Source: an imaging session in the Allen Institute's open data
# A moving background changes how cortical cells respond to a moving patch

One neuron in this mouse's primary visual cortex barely responded to a small patch of dots drifting left or up-left. It barely responded to a whole screen of dots drifting right. When the patch moved against that background, the cell responded strongly on three trials in four. What mattered to it was the disagreement between the two motions.

Six other cells also preferred opposed motions, and most of the seven lay in the deeper of two imaged planes. Around them were cells that preferred the two motions to agree, and cells that responded vigorously to the patch only while nothing surrounded it. Adding a background changed the total activity of this piece of cortex rather little, but it largely changed which cells were most active.

## The circuit and the experiment

Motion on the retina has two main sources. An object moves a small part of the image, whereas a turn of the head moves nearly all of it. Telling them apart requires a comparison between one place and its surroundings. In the mouse, primary visual cortex (V1) holds a map of small receptive fields, the regions of the scene to which individual cells respond. It feeds higher areas that include the anterolateral (AL), rostrolateral (RL) and anteromedial (AM) areas, all thought to belong to a pathway for motion and action.

Here, excitatory neurons carrying the calcium indicator GCaMP6f were imaged in all four areas at once, at depths of 175 and about 280 micrometres, for 69 minutes. The mouse, a six-month-old male, had its head fixed, was free to run and had no task. There were 666 distinct cells: 199 in V1, 168 in AL, 139 in RL and 160 in AM. “Activity” below means firing inferred from calcium. Position-specific responses peaked 0.1 to 0.2 seconds after a stimulus appeared, and timings are good to about one imaging frame, a tenth of a second.

After receptive-field mapping, 80 drifting gratings, and two minutes each of grey and black screen, the mouse saw 2,024 one-second displays of bright dots on black, half a second apart. Each showed a full-screen background, a central patch roughly 25 degrees across, or both moving in different directions. The background alone, which also filled the patch's place, stands in for the two moving the same way. Either all the dots or 60% of them moved together. Some displays of patch or background alone had no common direction.

## All four areas report the background, but mainly V1 reports the patch

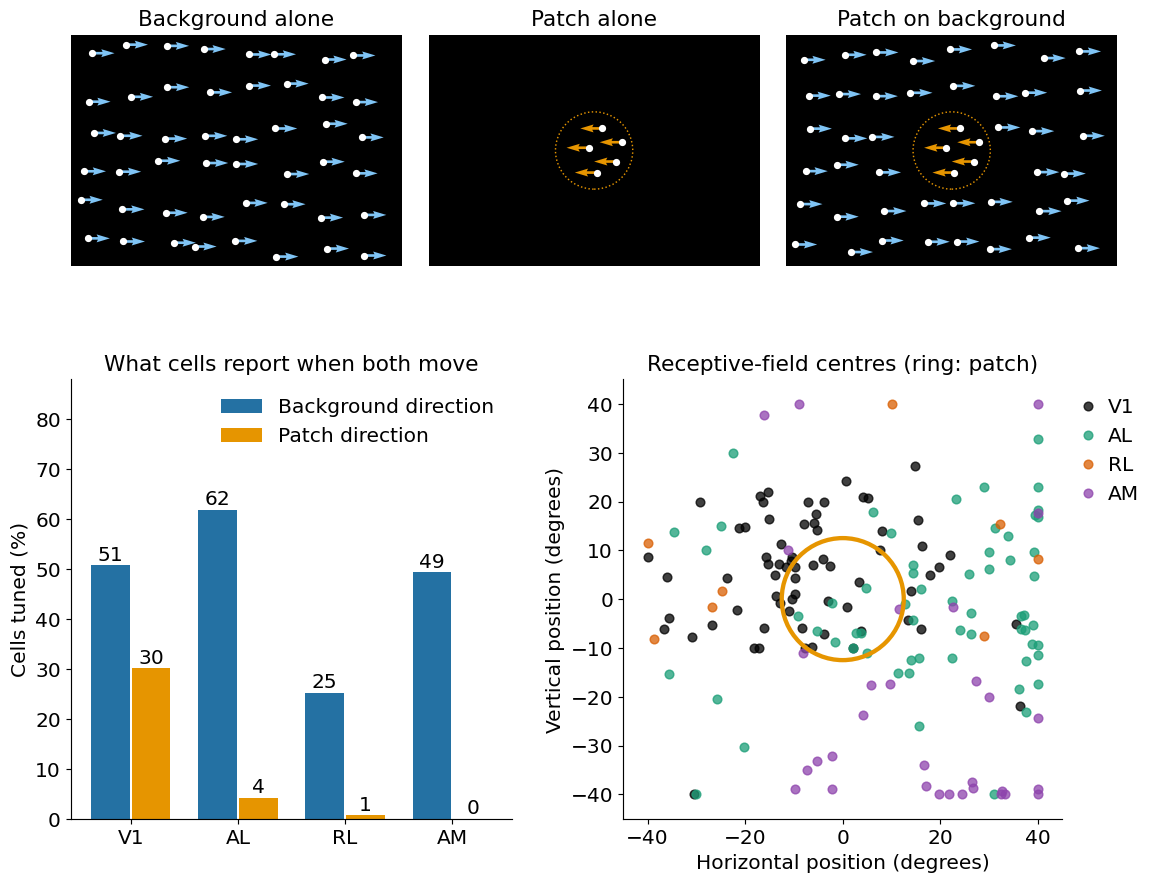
When patch and background moved together on the screen, the background's direction mattered to 51% of cells in V1, 62% in AL, 25% in RL and 49% in AM. The patch's direction mattered to 30% in V1, 4% in AL, one cell in RL and none in AM. About 1% would pass by chance.

AL carried the clearest account of the background. On held-out single trials, 130 AL cells identified which of four directions it took 92% of the time. The same number of cells reached 76% in AM, 71% in V1 and 57% in RL. For the patch, where guessing gives 14%, V1 reached 34% and AL 19%, while the other two areas stayed near chance.

Background-tuned cells tolerated noise well. With only 60% of dots moving their way, they kept 82 to 91% of their full response, depending on the area. Directionless dots gave 33 to 46%, and the opposite direction gave 19 to 29%. This fits cells that pool many dots and saturate early. Strong responses to coherent motion in AL and AM are known from other work (Sit and Goard, 2020).

It is tempting to conclude that higher areas discard the object and keep the background. This session cannot show that, because the sampled regions looked at different places. Mapped receptive fields lay a median 17 degrees from the patch's centre in V1, 31 in AL and 41 in AM. RL had too few clear fields to judge. Among cells with clear fields within 15 degrees of the centre, 7 of 27 in V1 and 2 of 13 in higher areas were tuned to the patch. Counting fainter fields widened the gap, to 18 of 49 against 2 of 33. The imaged part of V1 was better placed to see the patch, but the areas may also differ.

## Most V1 cells that see both motions want them to agree

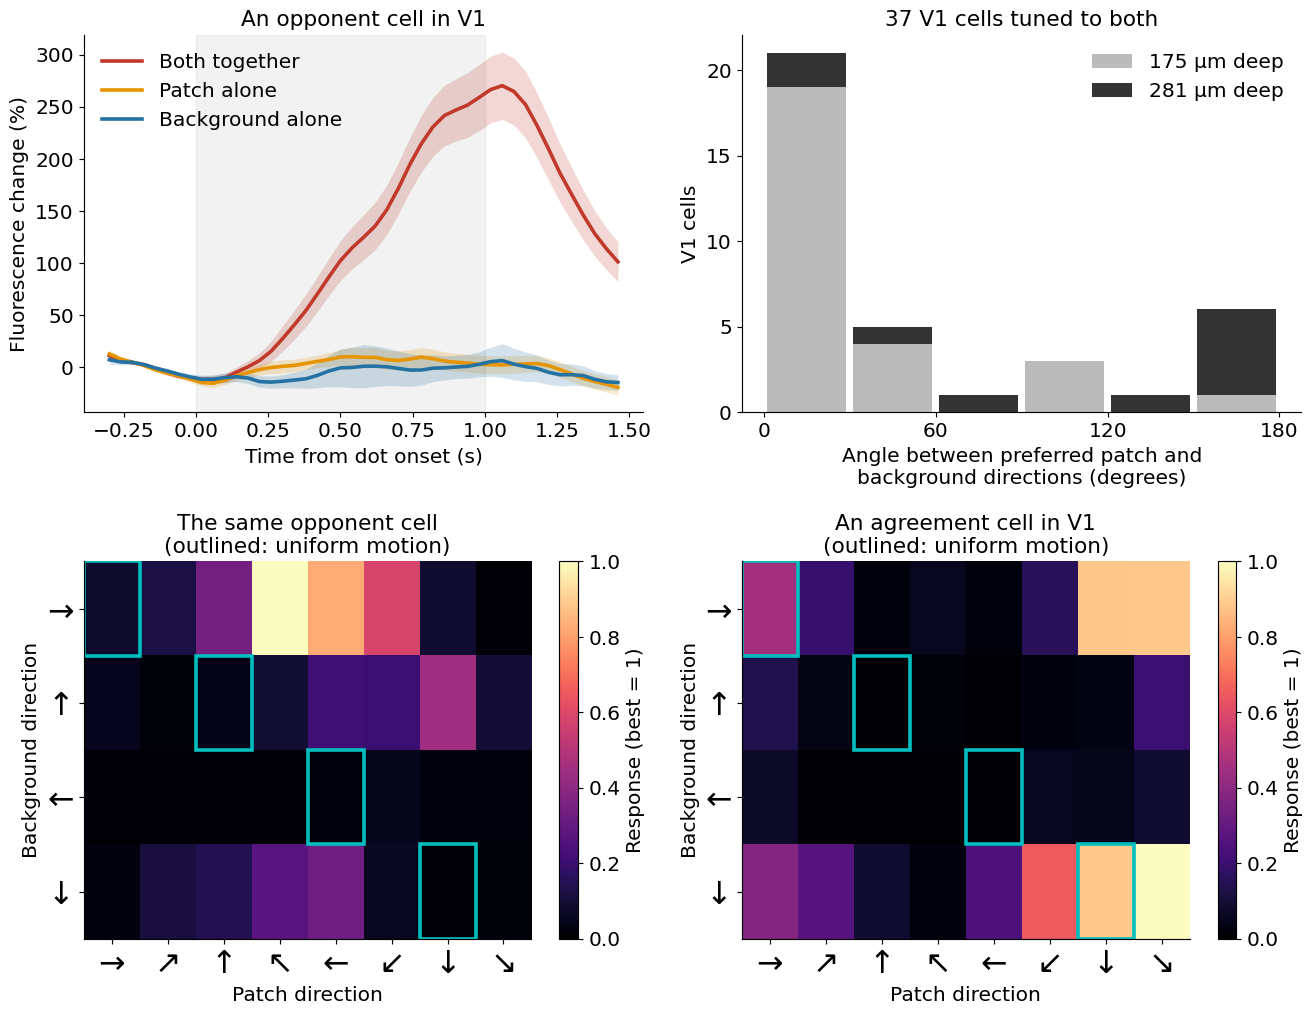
Thirty-seven V1 cells were tuned to both motions, and their two preferences were far from randomly paired (upper right). In 26, the preferred patch and background directions lay within 60 degrees of each other. In seven they were more than 120 degrees apart, and only four fell between. These preferences were stable: 36 of the 37 cells stayed on the same side of 90 degrees in the first and second halves of the dot displays.

Most of the 26 agreement cells needed both regions for a full response (example at lower right). On held-out trials, reversing the patch cut the typical cell to about 30% of its response, and reversing the background cut it to 16%. Reversing both left 4%. The patch alone, moving the right way, gave only 22%, whereas uniform motion with no distinct patch gave about the full response. For these cells a matching background helped rather than suppressed.

The likely mechanism is ordinary. A receptive field that straddles the edge of the patch collects the same preferred motion from both sides, and a firing threshold makes the whole response larger than its parts. Excitation between neighbours with similar preferences could add to this. The result is a population that favours uniform motion, such as a head turn would produce.

## Seven V1 cells want the motions to conflict

The seven opponent cells cannot be explained by pooling one direction over a large field. On held-out trials, the background alone gave a median of about 40% of their response to their best pairing, and the patch alone about 10%. In four, the pairing gave more than twice the sum of its parts. In the other three it was not reliably above the sum. Five of the seven favoured much the same pairing, a roughly leftward patch on a roughly rightward background. The preference for conflict reached half strength about 0.2 seconds after the dots appeared.

The strongest is the cell described at the start (left panels). Its fluorescence rose by about 250% on average when the patch moved left or up-left on a rightward background. It gave a clear response on 75% of those 88 trials, compared with 10% for the patch alone and 7% for the background alone.

This cell and a neighbour 27 micrometres away did something more: their preferred patch direction changed with the background. On an upward background they preferred patches heading obliquely down. On a downward background they preferred patches heading obliquely up, by roughly three- to fivefold. A fixed preference that the background merely turns up or down could not reverse in this way. Even so, neither was a general detector of conflict, since both responded little when the background moved left.

Six of the seven lay at 281 micrometres. Among cells tuned to both motions, opponent cells made up 6 of 10 at that depth and 1 of 27 at 175 micrometres (p < 0.001, for a comparison not planned in advance). Deeper cells gave clearer signals, but the split held among the clearest cells: 5 of 7 against none of 11. Opposed motion evoked about 16% less summed activity than uniform motion in the upper plane. It evoked about 15% more in the deeper one, but that excess came entirely from the six opponent cells. Conflict therefore did not make V1 as a whole more active.

The seven were separate neurons, with trial-to-trial fluctuations that correlated at 0.26 or less. All kept their preference when the mouse was still. The surrounding mesh of axons and dendrites leaned towards the same stimuli, but the signal in each cell body was at least about three times larger.

Excitatory neurons in the mouse superior colliculus, a midbrain visual centre, are known to be suppressed by a surround moving with the centre and boosted by one moving against it (Barchini and colleagues, 2018). The V1 cells might inherit such a signal through the thalamus. They might instead build it from oppositely tuned inputs on the two sides of the patch's edge. Both are guesses. The two cells with reversing preferences would need several such input pairs, or inhibition recruited whenever the motions match.

## A separate group responds only to an isolated patch

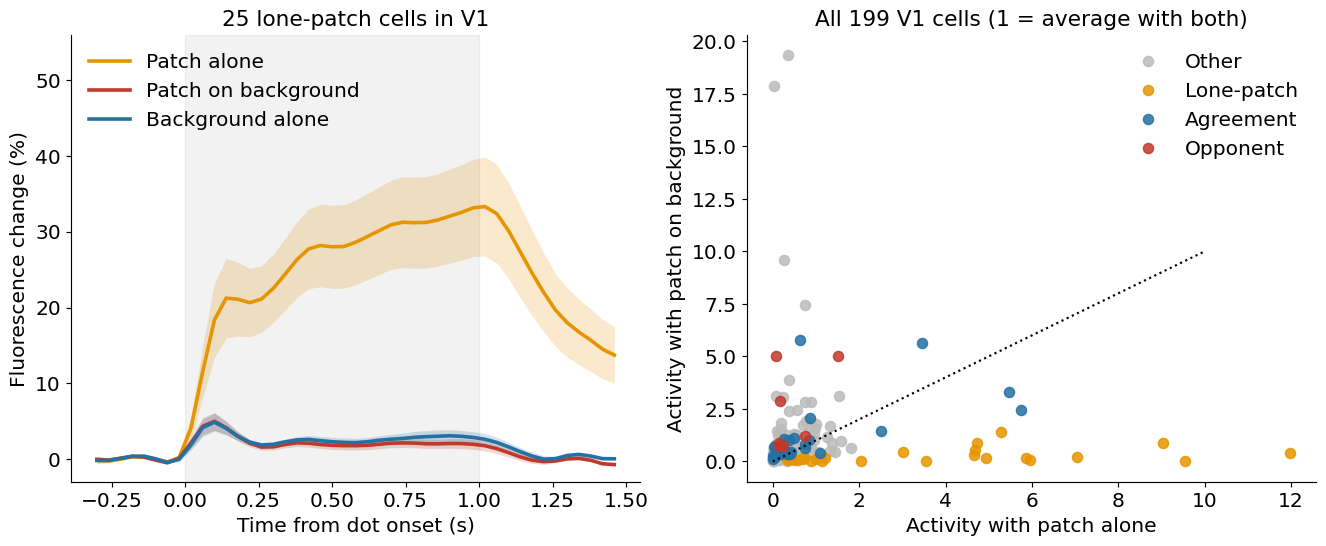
Twenty-five V1 cells, 13% of the sample, were driven by the patch alone at least three times as strongly as by the average display with a background. These lone-patch cells supplied 53% of all V1 activity when the patch was alone, and 3% once the background was added. The typical cell kept only 10% of its response, a result that held on trials not used to pick the cells. Higher areas contained another 21 such cells.

The surprise is how little they cared about direction. Only one of the 25 was measurably tuned to it, compared with 8 of 19 other V1 cells that responded well to the patch. Dots with no common direction drove them 87% as well as fully coherent dots. Nor did conflict rescue them: a background moving opposite to the patch left about 6% of the response. They seem to signal that something small is present in an otherwise empty scene. Whether patch or background needs to move is unknown, since stationary dots were never shown; the background's light alone might suppress them.

A lone patch leaves the screen darker, and the pupil was 30% wider by the end of those trials. Neither darkness nor the pupil was what drove these cells. On a wholly black screen they had only 6% of their patch-evoked activity. The background had also removed about four-fifths of their response within the first 0.2 seconds, before the pupil began to differ at about 0.3 seconds. Suppression was equally deep whether the mouse ran or sat.

Their silencing is part of a wider exchange of active cells (right panel). Total V1 activity with the patch alone was 86% of that with both. Yet the ranking of cells from most to least active correlated at only 0.27 between those two displays, against 0.94 between repeats of the patch alone. Only three of the twenty most active cells were shared. The newcomers mostly answered the background itself, as expected when about two-thirds of mapped V1 fields were centred outside the patch: the ranking with both matched that with the background alone at 0.90. Direction signals survived better. Of 27 V1 cells tuned to the lone patch's direction, 17 kept that preference on a background.

Other work shows that somatostatin-expressing inhibitory neurons pool activity across the upper layers of V1 and suppress responses to large stimuli (Adesnik and colleagues, 2012). Pooling across all preferred directions would give the indiscriminate suppression seen here. Its speed also leaves room for suppression inherited from the retina or thalamus. Twenty-two of the 25 cells lay in the upper plane, although that bias was not statistically secure. Adding the background left that plane's summed activity unchanged, while raising the deeper plane's by about 70%.

## RL responds most when a grating ends

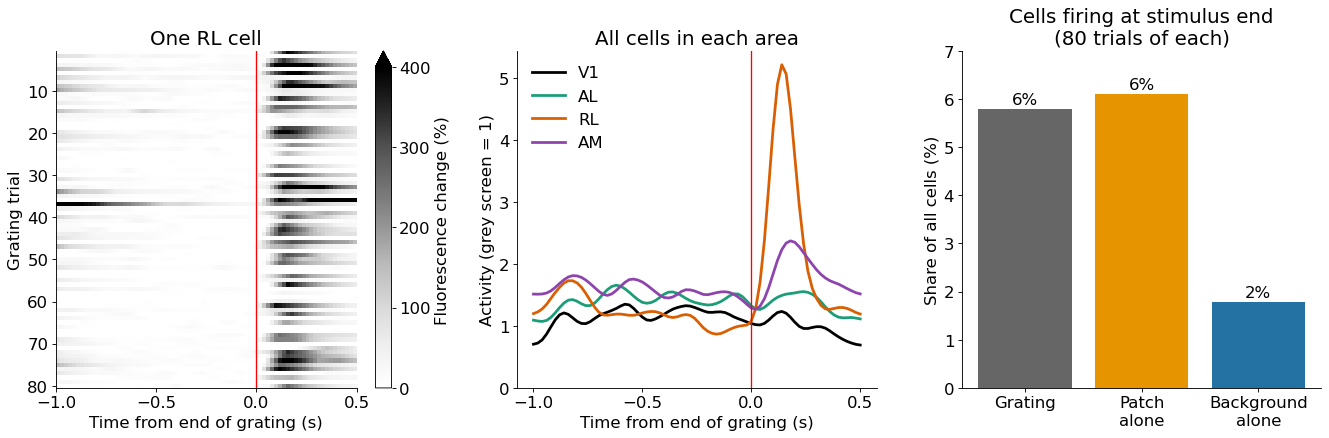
RL was the least informative area about dots, and its summed activity hardly changed while a grating drifted. When the grating vanished, its activity over the next third of a second rose to 3.4 times the level just before. The corresponding ratios were 1.4 in AM, 1.0 in AL and 0.8 in V1. The RL burst was the same size on trials without running.

This did not reflect a larger share of responding cells. Thirty-eight cells fired at the end of gratings, 5 to 7% of each area, with a typical peak 0.2 seconds after the ending. RL stood out because a few of its cells fired very hard, and two supplied 57% of its increase. Without them, its activity still doubled.

The most extreme cell (left panel) had no detectable firing during any of the 80 gratings or during two minutes of grey screen. It responded after 66% of the gratings, with an average fluorescence peak near 170% at 0.16 seconds. The streaks early in the panel are the fading remains of its previous response. Almost none of the 38 cells measurably distinguished which direction had just ended, although each direction was shown only about ten times.

After a grating these cells reached about five times their grey-screen activity. Release from inhibition is a plausible cause, but the evidence is thin: on held-out trials they had about half their grey-screen activity late in a grating, and so did the typical other cell. Not every ending worked equally well. Over 80 trials of each, 6% of cells fired when a grating vanished, 6% when the lone patch did and only 2% when the full background did (right panel). About half of the grating cells also fired after the lone patch, four to five times the chance overlap. One guess is that a screen of bright dots giving way to black leaves behind inhibition or adaptation that smothers the rebound.

## Some cells are most active when there is little to see

Twelve cells, about half of them in AM, were clearly suppressed by full-screen dots, falling to a median 23% of their activity during the one black period. They favoured darkness, with about 40% as much activity on grey as on black. Pattern mattered too, since gratings roughly halved their grey-screen activity. One guess is that they receive a steady drive that broad visual stimulation overrides through local inhibition. The count is rough, because calcium imaging reveals suppression only in cells that were already active.

Darkness itself did not quieten the cortex. With the mouse still, activity on black was 0.9 to 1.6 times that on grey across the eight planes. The return of light was more dramatic. The first dot display after two minutes of black evoked four to five times the usual activity in V1, AL and AM, while RL stayed within its ordinary range. The pupil's area had grown more than tenfold in the dark, so a wide pupil and a more sensitive retina could explain this without any appeal to surprise. It happened only once.

## The eye follows the background, and running raises activity

With the mouse still, its eye drifted along the background's direction on 84% of trials with both motions, and further when all dots moved together. It followed the lone patch on only 60%, where chance is 50%. This is probably the optokinetic reflex, which steadies the image against whole-field motion. The drift was tiny, probably under one degree per trial.

The mouse ran on 11% of dot trials, in a few bouts, and summed responses to displays with a background then roughly doubled in all four areas. The typical cell gained 40 to 50% in V1, AL and AM but nothing in RL, where the increase came from a minority. Such gains are usually attributed to arousal-related input acting on cortex and thalamus.

Neither behaviour created the direction signals. After allowing for running, pupil size and eye position and drift, 281 cells were tuned to the background, compared with 319 before. Seventy were tuned to the patch, compared with 68.

## What this adds up to

In this one mouse, a small region of V1 treated the same moving patch in three ways. One group of cells responded when it stood alone, a second when it merged into uniform motion, and a third when it moved against its surroundings. AL, looking mostly elsewhere, gave a nearly unambiguous report of the background. These are the ingredients for separating an object's motion from the animal's own, though nothing here shows that the mouse used them so. The most interesting lead is also the most fragile: the concentration of opponent cells at depth rests on seven neurons in one pair of planes, whose cortical layers were not verified.

